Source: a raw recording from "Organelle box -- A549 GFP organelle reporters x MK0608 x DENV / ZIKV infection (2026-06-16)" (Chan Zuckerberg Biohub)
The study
Live human A549 lung adenocarcinoma cells carrying one GFP organelle marker and one mCherry virus reporter are imaged with or without dengue or Zika virus, in MK-0608 (an inhibitor of viral genome replication) or DMSO.

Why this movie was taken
It is one of 16 fields of Zika virus plus 30 uM MK-0608 with this marker; comparison wells are Zika with DMSO, uninfected with MK-0608 and uninfected with DMSO (one field). It was not chosen for what it shows. Top left: GFP-TOMM20 (mitochondrial outer membrane). Top right: label-free phase, one plane. Bottom left: mCherry pAL17, a Zika translocation sensor; from general knowledge, such sensors are anchored in the endoplasmic reticulum and enter the nucleus once cut by viral protease. Bottom right: merge, GFP green, mCherry magenta. Four frames at 0, 6, 12 and 18 h after the first; filming began a few hours after virus addition, dose not given. 0.353 µm per pixel. Spinning-disk confocal; GFP is a maximum projection that may miss part of the cell depth. Gamma 0.7, fixed contrast, bright parts can saturate; bleaching, drift and focus are uncorrected. Cells can move, divide or detach unseen between frames.

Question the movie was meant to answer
With virus and MK-0608 both present, do sensor location, mitochondria or cells change over 18 h, and how?

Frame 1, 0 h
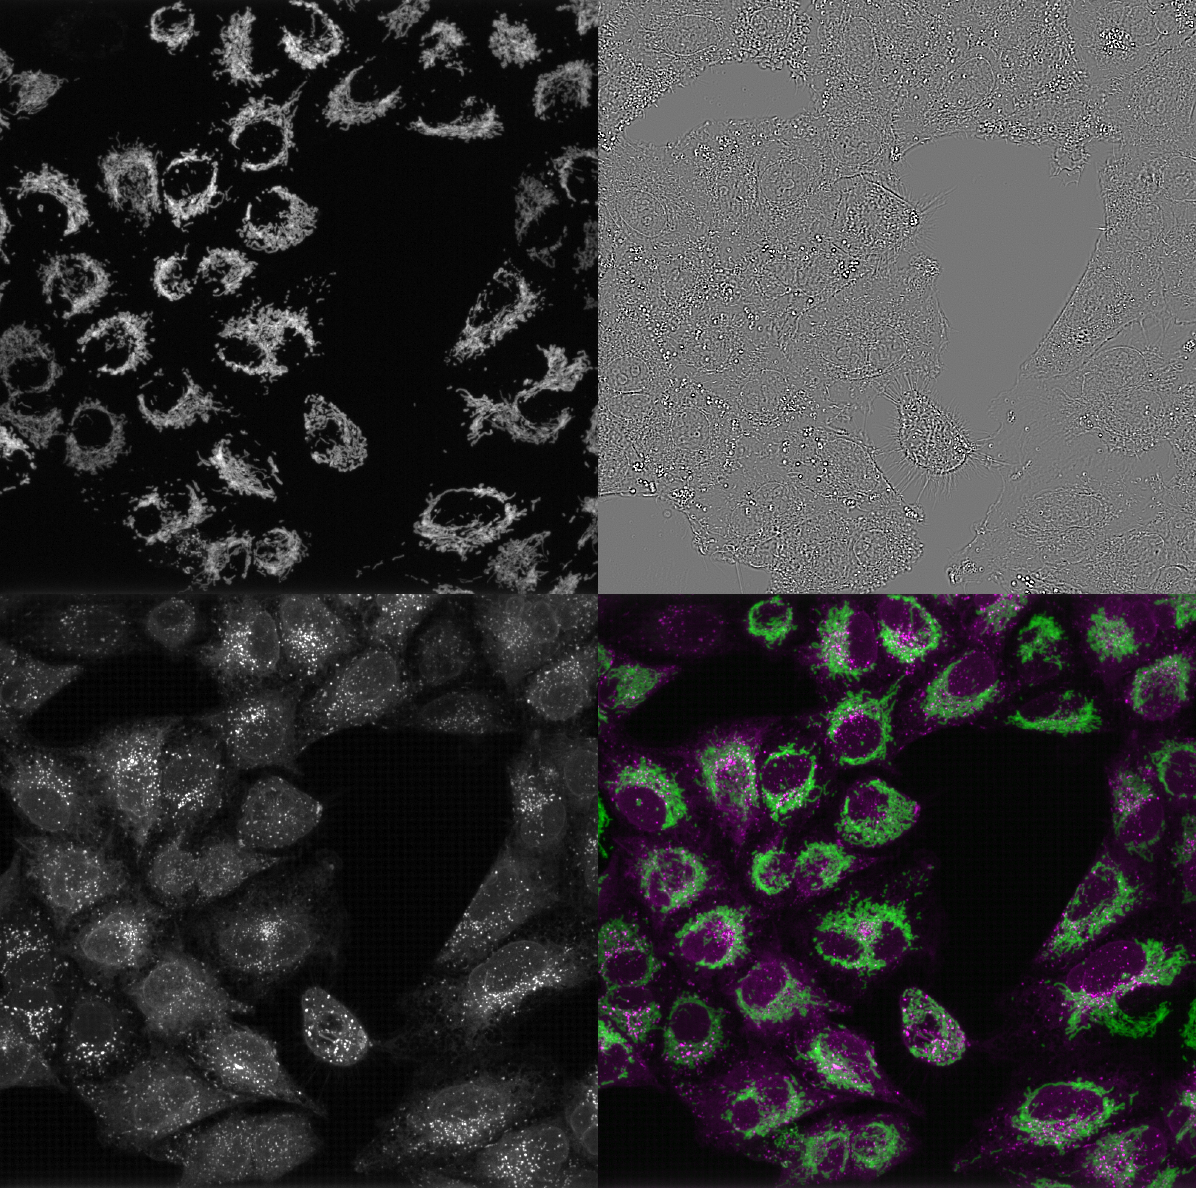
These A549 epithelial cells are set up to report whether Zika gets as far as making active protease. Zika RNA entering the cytoplasm is translated at the ER into a polyprotein, which host proteases and viral NS2B-NS3 cut. Viral polymerase then copies the genome, supplying templates for much more protein. MK-0608, a nucleoside analogue, should block that copying, so only incoming genomes could be translated, probably yielding too little protease to release much ER-anchored sensor into nuclei.

At this point the cells look largely healthy. They form spread, flat islands with open gaps, and TOMM20 outlines dense, mostly tubular mitochondria wrapped around nuclei or heaped on one side of them, with thinner strands reaching outward, so there is no widespread fragmentation. Uninfected wells show the same range. One compact cell at a gap edge, ringed by thin retraction fibres, has shorter, more separate mitochondria and bright sensor; it may be rounding for division, re-spreading after it, or retracting under stress, and infection cannot be inferred.

The sensor fills the cytoplasm as haze plus perinuclear puncta, possibly lysosomes holding acid-resistant mCherry. Several nuclei already show diffuse signal near cytoplasmic level, while others are darker. Uninfected wells, with or without drug, have the same haze, puncta and faint nuclei, so this is the sensor's resting pattern, probably incomplete anchoring or out-of-focus cytoplasm, and early cleavage need not be invoked. A later rise in the nucleus relative to the cytoplasm will be more informative than nuclear signal alone.

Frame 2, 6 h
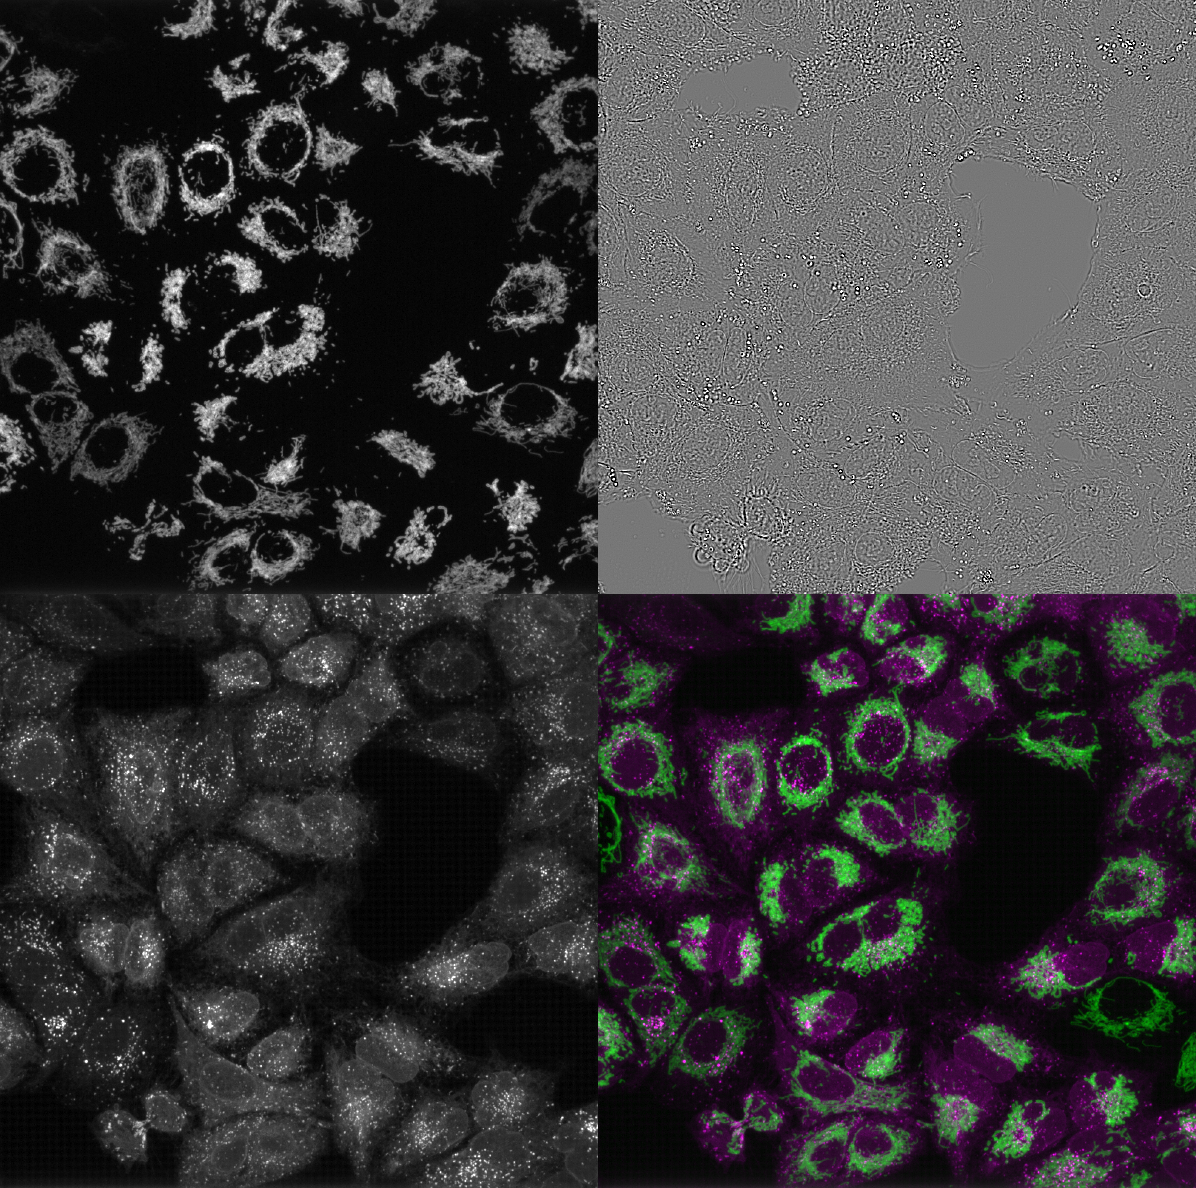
The culture is still growing and spreading, so virus plus drug has not stopped the cell cycle. One cell near the lower gap is in late cytokinesis, its two small, blebbing daughters joined by a narrow bridge with TOMM20-marked mitochondria shared between them. Several close pairs of small cells are probably recent daughters. Neighbours have moved into the gaps, and cell-free ground has fallen from about a tenth of the field to about half that, much as in uninfected wells. The compact cell cannot be traced.

Mitochondria differ between cells but have not shifted as a population. The large central cell and some neighbours hold thick, short, heaped mitochondria, while others keep long tubules, and across the field mitochondria are no rounder or thicker than at the start. Uninfected cells, with or without drug, show the same compact heaps beside the nucleus, so these need no viral or drug explanation; position in the cell cycle and cell crowding could account for them.

Some nuclei stand slightly above the surrounding sensor haze, but the number that clearly do so lies close to that in uninfected wells, and no field-wide shift into nuclei is evident. The untreated Zika field I compared is not clearly different yet either, so at this hour the sensor cannot say whether the drug is blocking anything. One TOMM20-labelled cell, already in the same place at the start, carries almost no sensor, so it cannot report infection.

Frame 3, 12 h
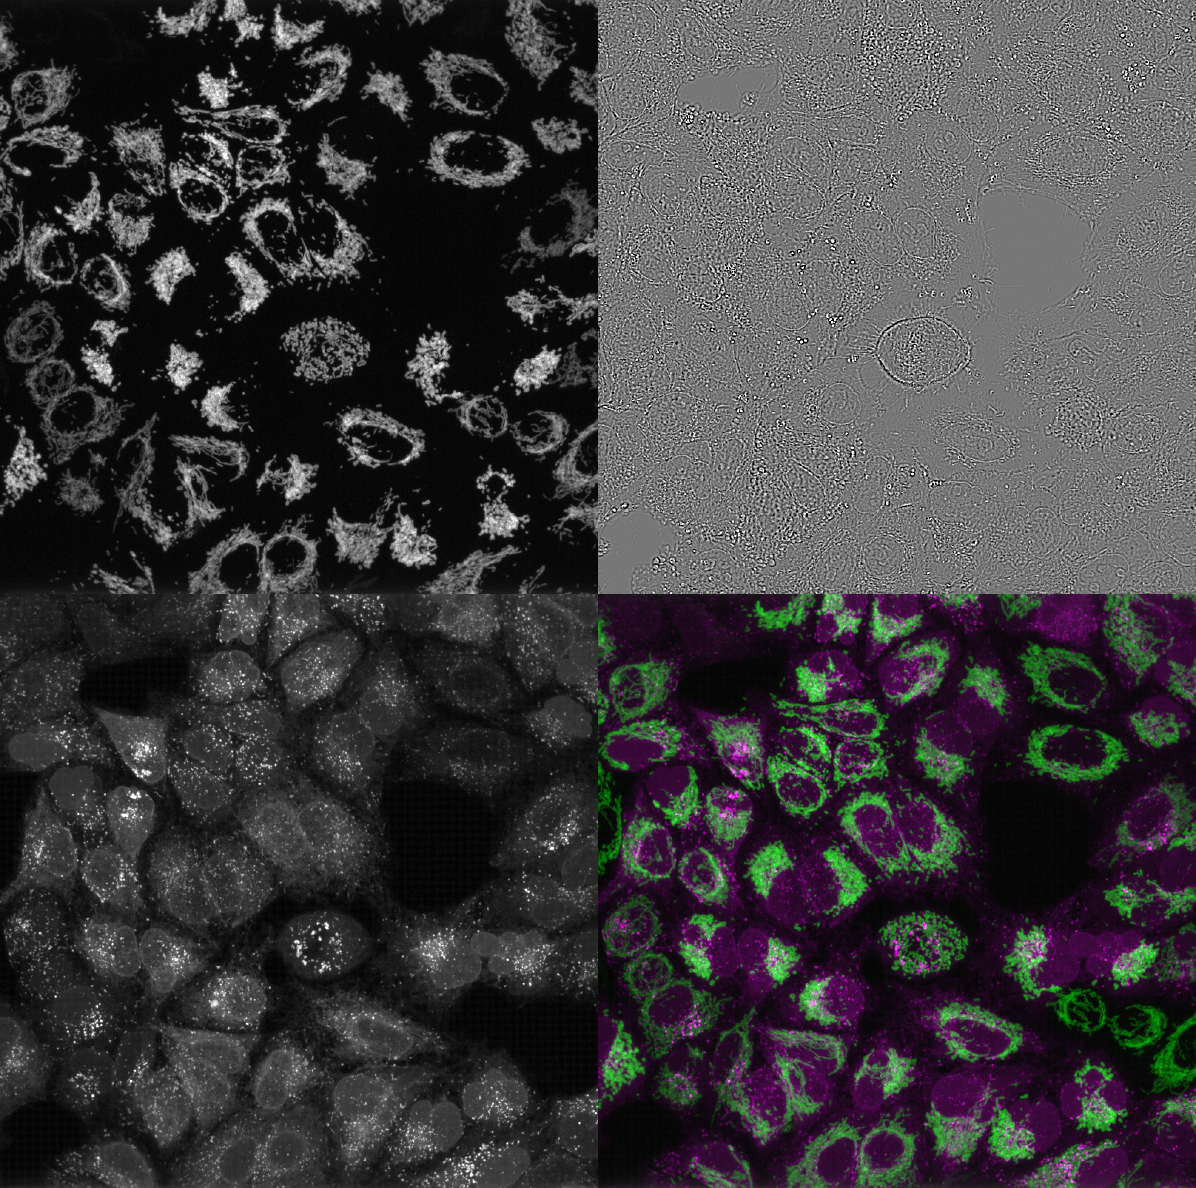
The cells are still dividing and filling space, now twelve hours into virus plus drug. The sensor-poor cell has given way to two smaller TOMM20-positive, sensor-poor cells in the same place, probably its daughters. Neighbours have spread further into all the gaps. At the central gap edge, a large cell has rounded up, with retraction fibres and short mitochondria scattered throughout. This is probably mitotic entry, when CDK1 activates Drp1-driven fission in other cells, but without visible chromosomes stress or early death remains possible.

Outside that cell, mitochondria have held their form. Compact heaps and crescents beside the nucleus coexist with long tubules, including a tight group of four cells above the central pair with long, fine mitochondria, and the population is no more fragmented than at the start. An untreated Zika field has already moved to rounder, more bead-like mitochondria by now, whereas uninfected fields with or without drug have not, so the treated cells still resemble uninfected ones here.

A few more nuclei look like smooth sensor-filled discs, but about a dozen stand at twice their surroundings, no more than six hours ago and close to the uninfected wells. In the untreated Zika field about three times as many do. The virus without drug has therefore released sensor widely by this time, and these treated cells lag behind, as expected if MK-0608 is holding back the genome copies that feed protease production. One field per condition makes that an inference rather than a measured drug effect.

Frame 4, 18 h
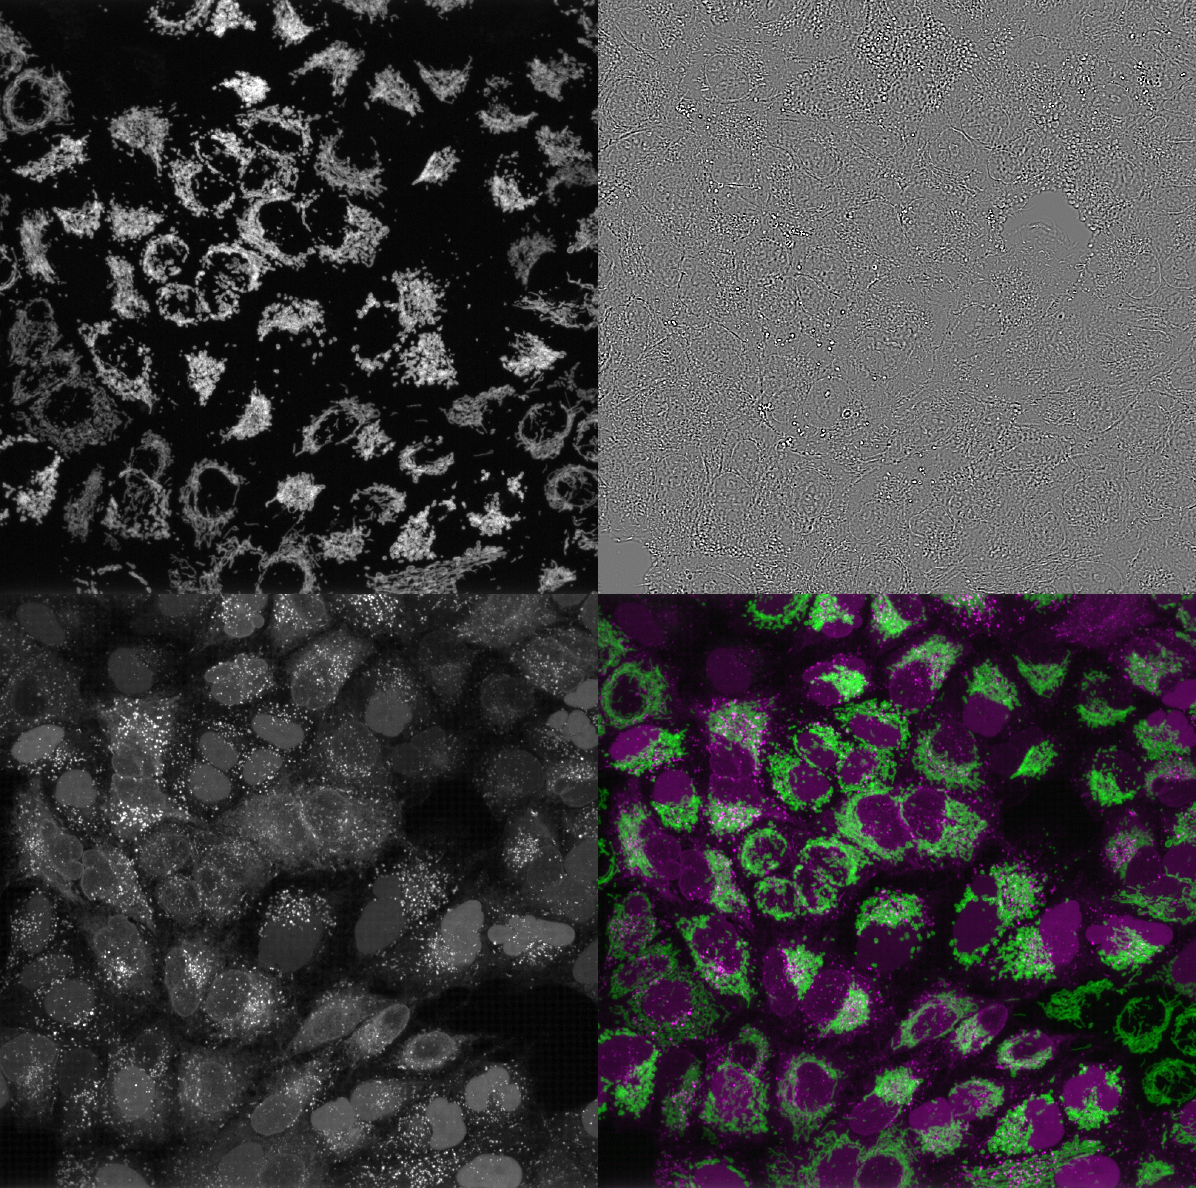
The sensor has now moved into nuclei in many cells but not all, and the cause is almost certainly the virus. About 33 nuclei stand as smooth discs at least twice as bright as a dim cytoplasm, against about a dozen six hours ago. Uninfected wells at the same hour keep 5 to 13, with or without drug, so host cleavage, leakage or mixing during mitosis does not explain the rise. An untreated Zika field reaches about 57 and had made its shift by 12 h. The treated cells thus behave as if protease production were delayed and reduced, not prevented. Either some genomes are copied despite the drug, or translation of incoming genomes slowly accumulates enough protease; the sensor cannot tell these apart. In Vero cells this compound, 7-deaza-2'-C-methyladenosine, had half-maximal doses of about 1 to 20 µM depending on the assay [PMC4862633], so 30 µM need not be absolute in every cell.

Four adjoining cells show the switch directly: six hours ago they had darker nuclei and long, fine mitochondria; now all four have sensor-filled nuclei, dim cytoplasm and short, bead-like mitochondria. The central pair beside them, and several spindle-shaped cells below, keep sensor in the cytoplasm.

Mitochondria are modestly rounder and shorter across the field, a change seen with virus but not in the drug-only or untreated uninfected fields, so drug or light alone is an unlikely cause. A tight trio has fragmented mitochondria without nuclear sensor, so the two do not always go together. Several bright nuclei are indented around a mass of puncta and mitochondria, but such masses also occur in uninfected cells.

The population still looks viable: gaps have closed or shrunk, and no widespread rounding or detachment is visible. The rounded cell is gone; closely paired cells nearby are compatible with division, but its fate is untraceable.

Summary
The sensor should stay tethered to the ER until Zika protease cuts it, after which the freed mCherry collects in nuclei. MK-0608 should limit protease by blocking the genome copying that feeds further translation. At 0 h the cells were spread in islands with mostly tubular mitochondria, and sensor lay in cytoplasmic haze, puncta and some faint nuclei, as in uninfected wells. By 6 h the culture was still dividing, shown by one late-cytokinesis pair, with no population change in sensor or mitochondria. By 12 h one sensor-poor cell had been replaced by two probable daughters and a large cell had rounded up, probably for mitosis; sensor and mitochondria still resembled uninfected wells, while an untreated Zika field had already shifted. By 18 h about 33 nuclei carried sensor at least twice their surroundings, up from about a dozen, while other cells kept it cytoplasmic. Mitochondria became modestly shorter and rounder in the same interval. Cells filled most gaps, without widespread rounding or detachment. Virus-dependent protease release, delayed and reduced but not prevented with the drug present, is the best reading.

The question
Largely answered. Sensor location changes late: nuclei strongly above their surroundings number about 6, 14, 13 and 33 at 0, 6, 12 and 18 h. A second field of this well ends at 34, uninfected fields end at 5 to 13 with or without drug, and an untreated Zika field has 39 by 12 h and 57 by 18 h. These counts include a background of roughly ten bright compact cells or nuclei. Mitochondria change only between 12 and 18 h, and modestly; the same change comes earlier and larger in the untreated Zika field and is absent from the drug-only fields, so drug or light alone is unlikely to cause it. Cells keep dividing and spreading, and cell-free ground falls from about a tenth of the field to a sliver, as in uninfected wells. What stays open is whether the late protease comes from genomes copied despite the drug or from translation of incoming genomes, and how large the drug effect is, since only one or two fields per condition were compared and fields of one well are not independent. Viral RNA per cell and per-cell nuclear-to-cytoplasmic ratios across all wells would settle both.

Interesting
1. Several sensor-bright nuclei at 18 h are indented around a compact mass of puncta and mitochondria. In A549 cells Zika replication vesicles gather on one side of the nucleus, and in West Nile infection mitochondria condense with them by 30 h [PMC13288479], so viral remodelling could do this. Confidence is low: uninfected cells also carry one-sided mitochondrial heaps and some lobed nuclei, and the four-cell cluster has nuclear sensor with mitochondria all round. Test with NS3 or double-stranded RNA staining and blinded scoring.

2. Adjacent cells often share a sensor state: four adjoining cells switch together between 12 and 18 h, while the neighbouring central pair does not. Sisters may inherit viral RNA or protease, or neighbours may share local conditions. Confidence is low to moderate, since most lineages are untraced. Test with frames every 10 minutes and lineage tracking.

3. The sensor-poor state is present from 0 h, passes to probable daughters by 12 h, and those cells still have largely networked mitochondria at 18 h. The reporter may be silenced or lost, and sensor expression may itself burden mitochondria, or these cells may simply be uninfected, which they cannot report. Inheritance is fairly likely; the burden is speculative. Test by sorting sensor-poor cells, genotyping them, and comparing mitochondria with and without virus.

